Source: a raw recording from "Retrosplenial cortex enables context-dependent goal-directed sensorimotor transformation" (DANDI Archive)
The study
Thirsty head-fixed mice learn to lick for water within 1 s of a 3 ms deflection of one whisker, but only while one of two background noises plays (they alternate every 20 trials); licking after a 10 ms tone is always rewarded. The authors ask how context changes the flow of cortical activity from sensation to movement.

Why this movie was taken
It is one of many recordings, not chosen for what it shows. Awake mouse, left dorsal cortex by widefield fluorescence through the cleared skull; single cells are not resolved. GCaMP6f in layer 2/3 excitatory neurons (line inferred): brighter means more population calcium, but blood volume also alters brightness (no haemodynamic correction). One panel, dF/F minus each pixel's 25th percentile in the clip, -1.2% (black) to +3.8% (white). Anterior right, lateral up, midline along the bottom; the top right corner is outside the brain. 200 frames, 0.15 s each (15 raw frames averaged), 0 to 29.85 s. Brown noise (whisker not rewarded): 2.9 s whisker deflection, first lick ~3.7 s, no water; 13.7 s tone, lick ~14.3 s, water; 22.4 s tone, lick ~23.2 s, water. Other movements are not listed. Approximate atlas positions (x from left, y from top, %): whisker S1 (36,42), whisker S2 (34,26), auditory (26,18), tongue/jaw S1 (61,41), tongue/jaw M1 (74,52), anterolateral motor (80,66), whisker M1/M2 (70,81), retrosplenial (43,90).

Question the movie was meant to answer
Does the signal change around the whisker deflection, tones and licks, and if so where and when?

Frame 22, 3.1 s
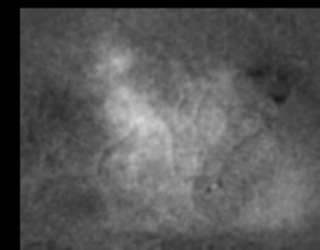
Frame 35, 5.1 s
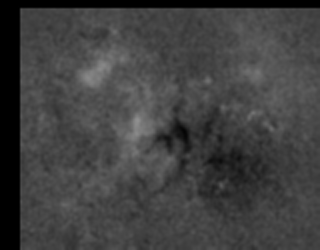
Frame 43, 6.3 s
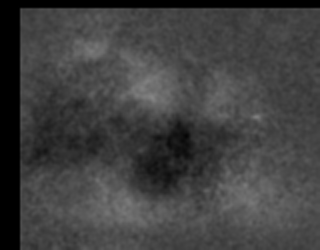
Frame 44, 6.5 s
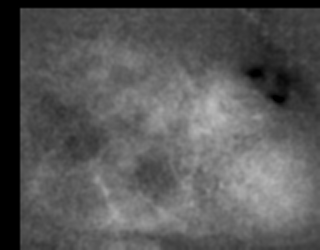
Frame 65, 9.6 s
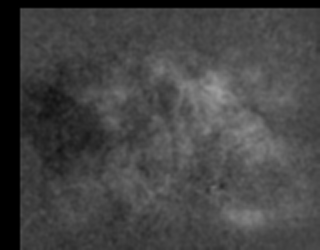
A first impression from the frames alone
Frontal brightening does not scale with the movement signature: strong at 3.3, 6.5 and 28.1 s, weak around both tone-triggered rewarded licks. Seen: the margin darkens strongly at 3.3-4.2, 14.3 and 22.9 s and more weakly at 6.5 and 28.1 s. The rounded medial frontal lobe is clearly raised at 3.3, 6.5 and 28.1 s but only faint at 14.3 and 22.9 s. The cortex between it and the margin, around tongue/jaw M1, is bright in the first group and dim in the second. Established: a GFP mouse also brightens medially in front around licks, so the rise cannot simply be called firing. Inference: a single artefact driven by one movement should scale with the margin signal, and here it does not. Either there are two kinds of movement, or frontal layer 2/3 joins touch-triggered and self-initiated movements more than tone-triggered licks. This is only five events, and baselines differ.

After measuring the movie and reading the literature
Front-of-brain glow is weaker around tone-triggered licks
In one half-minute recording, the front of a mouse's cortex reached a lower peak brightness around two tone-triggered licks than around one whisker-triggered lick and two unlisted movements, although the movement-sensitive edge of the image darkened most on the tone licks; five events and a control mouse with a similar mismatch cannot show that the cause is nerve-cell activity.

What cannot be tested here comes first: there is no video, no blood-volume correction, no raw frames for brain shift, and no tone trial in any of the 5 other movies. Cause is therefore open.

The first reader noticed that the front of the cortex and the dark anterior-lateral edge do not rise and fall together. This is seen. Using edge pixels that never reach the display floor, the edge darkens most around the two tone licks, while the medial frontal lobe peaks highest in the other three events (1.58, 1.73, 1.24 against 0.91 and 0.67 percentage points). By peak this order holds in 48 of 48 analysis choices; by mean it holds in only 15 of 48 for the lobe, because the unlisted brightenings last about 0.3 s whereas task-lick brightenings last 1.2-1.8 s. The tongue/jaw part is weaker evidence: 0 of 5 events exceed that region's own fluctuations, which reach 1.7 points with no edge movement.

The inference was that one movement artefact should scale with the edge. In the one GFP mouse, which has no calcium sensor, edge, sinus and vessels change too, and the frontal rise varies about twofold in the lobe and more than threefold in tongue/jaw cortex across 3 events while the edge dip varies by about a third. Failure to scale therefore does not separate neurons from movement, light or blood. Nor does amplitude: 3 of 3 non-tone lobe peaks exceed GFP in a short window, but GFP overtakes them in longer ones, and 0 of 4 events in another GCaMP mouse exceed it.

Unlisted movements are not uniformly strong: the same mouse had a weak one in another session. Five events grouped after looking give a one in ten chance that the tones are the two lowest. A fit removing edge and sinus left no tone difference. Removing shared non-frontal signal kept the whisker and unlisted lobe peaks above the null and the tones below, which is the best remaining support.

Processing matters. Subtracting each pixel's 25th percentile cannot create the event differences, but averaging 15 raw frames blurs 0.15 s, which matters for 0.3 s peaks, and the clip is an excerpt of 3,000 of 442,890 raw frames. Display clipping distorted the apparent edge size.

The paper plots whisker-hit minus tone-hit maps, and a related study found that widespread activity largely follows movement and that a calcium-insensitive control still brightens at the front. Commitment: the peak mismatch is real in the pixels; a mixture of movement, blood, state and trigger is most likely (60%); a frontal preference by trigger is not shown (about 8%).

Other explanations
1. Two kinds of movement, brief body/whisker movements versus sustained licking (about 45%, may coexist). For: 2 of 2 unlisted events have brief lobe peaks, 3 of 3 task events sustained ones. Against: this puts the whisker event with the tones, whereas frontal peak size puts it with the unlisted events. No video here.
2. Frontal layer 2/3 joins touch-triggered and self-initiated movements more than tone licks (about 8%). For: tones lowest by peak, 48 of 48 analysis choices. Against: 2 tones, 1 whisker trial; chance 1 in 10 that the tones are the two lowest, grouping chosen after looking; lobe and wM means do not hold it; tjM1 0 of 5 beyond its null; unlisted events elsewhere weak; whisker and tone also differ in reward and sensory drive.
3. A single movement artefact scaling with the margin (about 5%). Against: inverse relation, stimulus-specific sensory patches. But non-scaling is not a clean test, since GFP also fails to scale.
4. Dark shading spreading from the margin over lateral frontal cortex and cancelling the rise (about 20% as contributor). For: darkening extends into the lateral strip at 22.9 s. Against: GFP tjM1 stays positive with a deeper margin dip; wM and medial lobe also differ.
5. Ongoing state/baseline (about 35% for tjM1 and ALM). For: tjM1 fell from 1.10 to 0.18 in the frame spanning the second tone, before the margin moved; 0 of 5 tjM1 peaks exceed the null.

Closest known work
Nearest opened: PMC13313688 (source; opened). Same task and mice; averages whisker and tone licks and reports early wM1/2 and RSC differences. Left as new: only the single-trial mismatch between frontal peak and image margin, including unlisted movements.
PMC8285666 (opened): related whisker task; wM2/ALM drive after whisker deflection, transient orofacial suppression, widespread activity largely explained by movements, tdTomato mice still show smaller positive midline and frontal signals. Differs: delayed licking; no tone-lick versus self-initiated comparison found in passages read.
PMC12119086 (opened): GFP changes with movement, mostly haemodynamic; authors name licking/chewing among the strongest drivers of brain movement. Differs: mainly V1/ACC, running.
PMC7332290 (opened, passages): movement- and lick-task GCaMP maps reaching frontal areas; no tone-versus-touch contrast.
Abstracts only: PMC9671502 (cortex-wide activity before self-initiated lever pulls), PMC13346651 (wM2/ALM context signals), PMC6859494 (tjM1 in whisker-triggered licking).

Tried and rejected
A first event script double-scaled the data; its numbers were discarded. An automatic margin-onset detector took slow drifts and recovery phases as events, so onsets were chosen by hand from the margin trace; shifting them by one frame either way is covered in a check. Linear fits of frontal signal on margin and sinus left residuals that did not separate the tones (lobe +0.43 whisker, +0.49 and +0.34 tones, +0.23 at 27.9 s), which counts against a tone-specific deficit; the sinus predictor also carries retrosplenial signal, so it may over-correct. My earlier statement that the order survives all baselines was wrong for means and is withdrawn. True shift could not be estimated without raw frames.

